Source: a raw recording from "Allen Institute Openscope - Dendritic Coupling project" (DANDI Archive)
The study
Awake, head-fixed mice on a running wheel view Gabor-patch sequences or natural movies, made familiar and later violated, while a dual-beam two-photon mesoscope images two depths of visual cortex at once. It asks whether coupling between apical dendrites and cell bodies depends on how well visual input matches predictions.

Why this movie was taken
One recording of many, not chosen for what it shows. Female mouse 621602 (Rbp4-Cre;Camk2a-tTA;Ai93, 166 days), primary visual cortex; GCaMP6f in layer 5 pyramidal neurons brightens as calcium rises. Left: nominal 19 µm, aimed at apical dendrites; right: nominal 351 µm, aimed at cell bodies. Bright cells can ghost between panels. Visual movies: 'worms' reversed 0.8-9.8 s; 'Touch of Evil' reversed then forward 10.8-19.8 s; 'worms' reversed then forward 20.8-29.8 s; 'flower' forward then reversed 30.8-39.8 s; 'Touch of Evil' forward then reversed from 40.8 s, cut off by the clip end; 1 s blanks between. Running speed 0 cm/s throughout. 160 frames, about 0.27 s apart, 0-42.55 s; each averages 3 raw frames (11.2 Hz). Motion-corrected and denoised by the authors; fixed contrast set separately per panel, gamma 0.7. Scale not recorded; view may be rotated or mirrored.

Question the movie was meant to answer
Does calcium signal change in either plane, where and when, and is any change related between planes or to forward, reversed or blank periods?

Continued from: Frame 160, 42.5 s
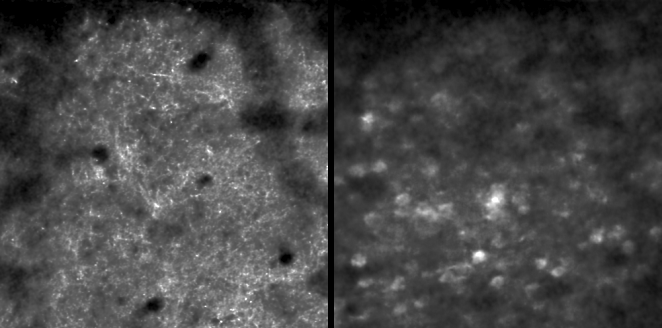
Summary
Layer 5 pyramidal neurons receive local and feedforward input mainly near their somata and feedback in their layer 1 tufts; back-propagating and dendritic spikes can link the two. In this stationary mouse, both compartments showed sparse, brief calcium rises, on a background that was mostly steady but sometimes brightened broadly.

Two touching somata rose at 0.5 s, before the first movie, and selected tuft branches at 0.8 s. A forked tuft event followed at 1.9-2.4 s, and a soma peaked at 6.7 s. The central cluster flared at 17.9 s without a comparable tuft rise, and cluster and tuft segments rose together at 22.5 s. Several tuft branches lit at 27.6-28.4 s, with a soma brightening about 0.3 s later. From 29 s, activity passed between somata, with joint episodes at 30.8, 33.4, 36.4 and 38.0 s, and a tuft-only one at 32.6 s. The broadest rise came at 34.3-35.1 s, over most of the deep plane and part of the tuft mesh. Most single-cell signals decayed within about a second, fitting short bursts, and scattered somata were still rising at 42.5 s.

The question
Partly. Calcium changes clearly in both planes: selected branches at 27.8 s, different somata at 35.3 and 42.5 s, and both planes broadly at 34.5 s.

Coupling is suggested, not proved. One soma near the field edge and one tuft segment beside a small vessel rose together at 33.4, 34.5-34.8 and 41.2 s. They track each other across the clip (correlation 0.77; at most 0.50 when one trace is shifted in time) and lie at different positions, so bleed-through is unlikely. Other events occur mainly in one plane (17.9, 32.6, 37.5 s). That is expected even in coupled cells: in other V1 recordings about 40% of somatic events fade before the tuft, while only 1.4% of tuft events lack a somatic partner (PMC6974354). No branch can be traced to its soma, so shared input remains an alternative.

No consistent relation to direction or blanks appears. Events occur in forward and reversed periods and in blanks (20.1-20.6 s). Broad rises at 0.5-1.3 and 30.2-31.0 s span movie onsets but begin before them, and the largest falls at no transition. Reversal times within movies are inferred, and single presentations cannot separate visual from spontaneous activity.

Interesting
1. One soma and one tuft segment rise together three times within 8 s. They may belong to one cell, or to two cells driven together; the second joint event also fell within the broad rise at 34.5 s. I am confident of the repetition, moderately of a shared cell. A z-stack tracing the branch, sparse labelling, or a longer recording of the same pair would test it.

2. Separate tuft branches become active together at 27.6-27.8 s, about 0.3 s before one upper soma clearly brightens. This could be a dendritic spike spreading through one tuft, with a slower somatic signal, or several cells sharing feedback. The event is certain; its origin is not. Faster imaging or dendritic recording would help.

3. Tuft segments often lose signal before somata active at the same time (22.7-23.0, 31.6, 35.1, 36.9 s). Slower somatic calcium signals are known from these neurons (PMC6974354); shorter tuft activity could add to it. I am fairly confident of the pattern, but not that the compartments share cells. Decay times from traced cells after evoked spikes would tell.

4. One compact, filled soma stays very bright throughout (0.0-42.5 s). Excess indicator or high resting calcium, possibly in an unhealthy cell, is more likely than firing; I am fairly sure of its steadiness, although its centre sits near the display limit and small rises could be hidden. Calcium-insensitive excitation, checks for indicator in the nucleus, and targeted recording could separate these.

